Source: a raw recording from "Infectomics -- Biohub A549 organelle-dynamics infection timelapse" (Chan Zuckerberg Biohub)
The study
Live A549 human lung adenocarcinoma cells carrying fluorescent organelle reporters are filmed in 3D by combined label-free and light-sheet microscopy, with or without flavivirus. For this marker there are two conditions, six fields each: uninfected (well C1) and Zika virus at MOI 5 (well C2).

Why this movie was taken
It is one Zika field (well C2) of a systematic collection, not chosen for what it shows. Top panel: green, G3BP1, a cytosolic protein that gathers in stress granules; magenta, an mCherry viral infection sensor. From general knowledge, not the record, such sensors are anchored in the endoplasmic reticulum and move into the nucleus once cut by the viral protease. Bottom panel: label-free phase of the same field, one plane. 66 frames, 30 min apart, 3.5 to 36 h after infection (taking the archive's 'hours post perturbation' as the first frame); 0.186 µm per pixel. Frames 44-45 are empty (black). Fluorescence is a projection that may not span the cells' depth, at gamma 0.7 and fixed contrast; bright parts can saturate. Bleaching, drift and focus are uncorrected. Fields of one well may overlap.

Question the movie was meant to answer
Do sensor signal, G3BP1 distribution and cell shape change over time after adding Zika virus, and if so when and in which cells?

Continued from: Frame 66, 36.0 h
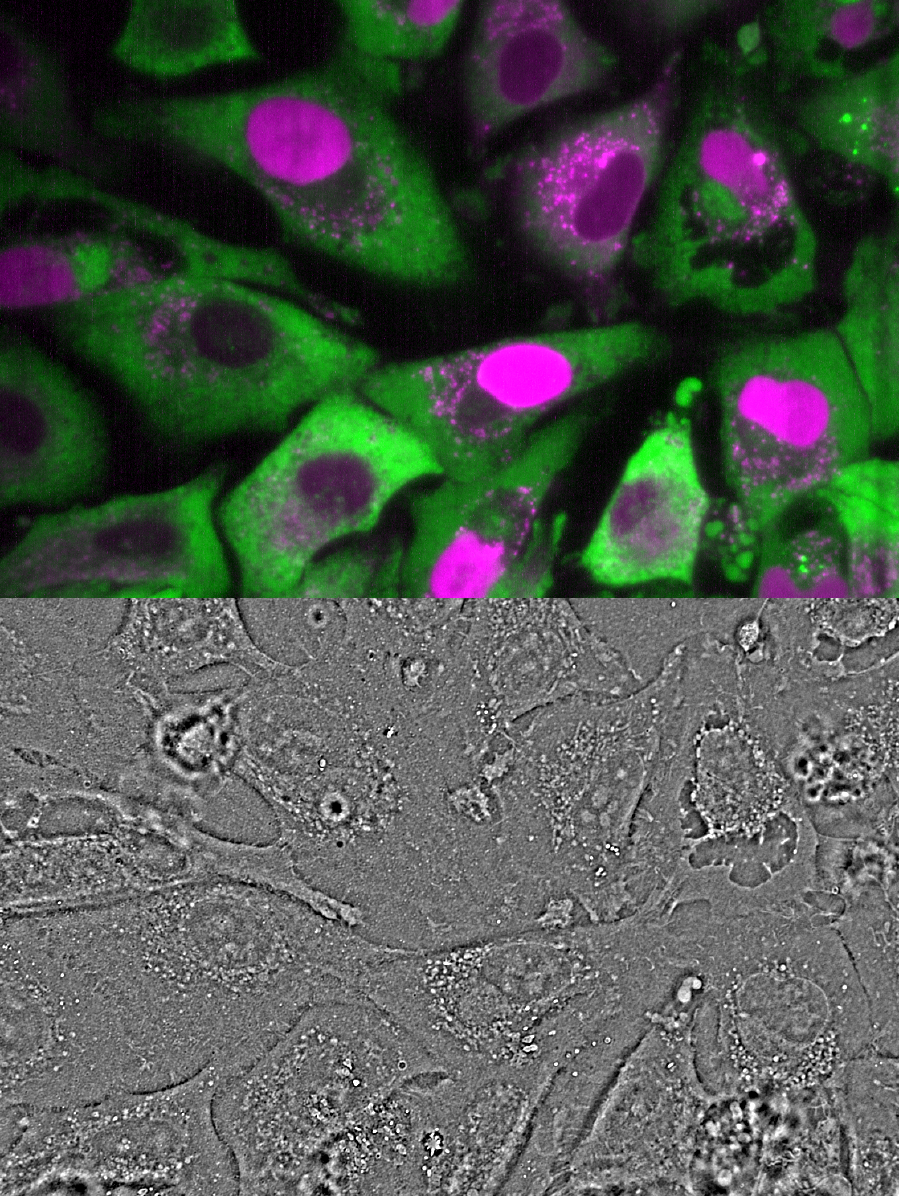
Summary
Zika's polyprotein is cut partly by a viral protease, which the sensor should report by releasing mCherry into nuclei. G3BP1 shows whether stalled translation assembles stress granules. From 3.5 to about 11 h the A549 cells moved and divided normally, with diffuse G3BP1 and no convincing sensor response. From 11-12.5 h mCherry began to build up in individual nuclei, becoming probable protease activity by 14 h and involving more cells by 16-20 h. A sensor-positive cell still divided at about 20 h, and its daughters rebuilt nuclear mCherry. Persistent G3BP1 dots appeared in one cell from 16.5 h and in a few more from 18.5 h. Sensor-positive cells began retracting or losing nuclear label at 23-24.5 h. Six collapsed into blebs: three by 26.5 h, two at 30.5 h and one at 35.5 h. Death was probably apoptotic-like, followed by membrane rupture. Meanwhile dark-nucleus cells divided around 27 and 31 h, and some of the brightest cells remained attached at 36 h, so responses were asynchronous.

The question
The movie answers largely yes. Sensor signal clearly changes: nuclei that were mostly faint at 3.5-8 h diverge by 16 h, and at 36 h very bright nuclei sit beside dark ones. G3BP1 stays mainly diffuse; dots form in a minority of sensor-positive cells from 16.5 h onward, and their identity as stress granules is unproven. A minority is what fixed Zika-infected Huh7 cells show as well [PMC6613768]. Lasting shape change comes last, as blebbing death in sensor-positive cells (26.5, 30.5 and 35.5 h); earlier rounding was mostly mitotic. In two uninfected fields nuclei stay dim throughout (none above about a third of the display range, against saturation here) and persistent dots do not build up, whereas a second field of the Zika well brightens from about 12.5 h, gains dots by 20 h and contains blebbed corpses by about 28 h. Attribution to Zika is therefore well supported but not proven: each condition is a single well, there is no viral stain, cells enter and leave view, and focus varies. Nuclear lobing is not a sign of infection, since uninfected nuclei lobe too.

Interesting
1. Sister cells often respond together. The two daughters of the 8 h central division became two of the three earliest bright nuclei, rising in parallel; the daughters of the 12 h right-hand division were dark at birth and brightened in step to about four times that level by 22.5 h; both open-edge daughters rose, unequally. One high-G3BP1 pair diverged, one sister rising from about 17 h while the other stayed dark. Infection before or near division, passed to both daughters, would explain this. Confidence is moderate, from four pairs, because sisters also share sensor level and neighbourhood. Lineage tracking across all fields with viral RNA staining, comparing sisters with unrelated neighbours, would test it.

2. Several bright-nucleus cells hold a G3BP1-depleted juxtanuclear zone, recognisable from about 16 h and sharp at 30.5-36 h. It could be a perinuclear replication compartment, which other work sees rising from 16 h [PMC10754076], or crowded Golgi and lysosomes, because uninfected cells show fainter perinuclear zones too. The zone is fairly certain, its identity is not. Fixing and staining for double-stranded RNA, NS3, Golgi and LAMP1, or correlative electron microscopy, would test this.

3. Neither sensor brightness nor G3BP1 dots predict death well. Of the three nuclei brightest by 20 h, one faded from 23 h and its cell died by 26 h while two survived to 36 h, and several moderately labelled cells died. Dots preceded four deaths, but one dotted cell lived from 16.5 to 36 h, and two cells died without obvious dots. Death may depend on individual stress responses. Confidence is moderate, since expression varies. Baseline-normalised tracking across all fields, with caspase reporters, membrane-rupture dyes and G3BP1 knockout, would test it.

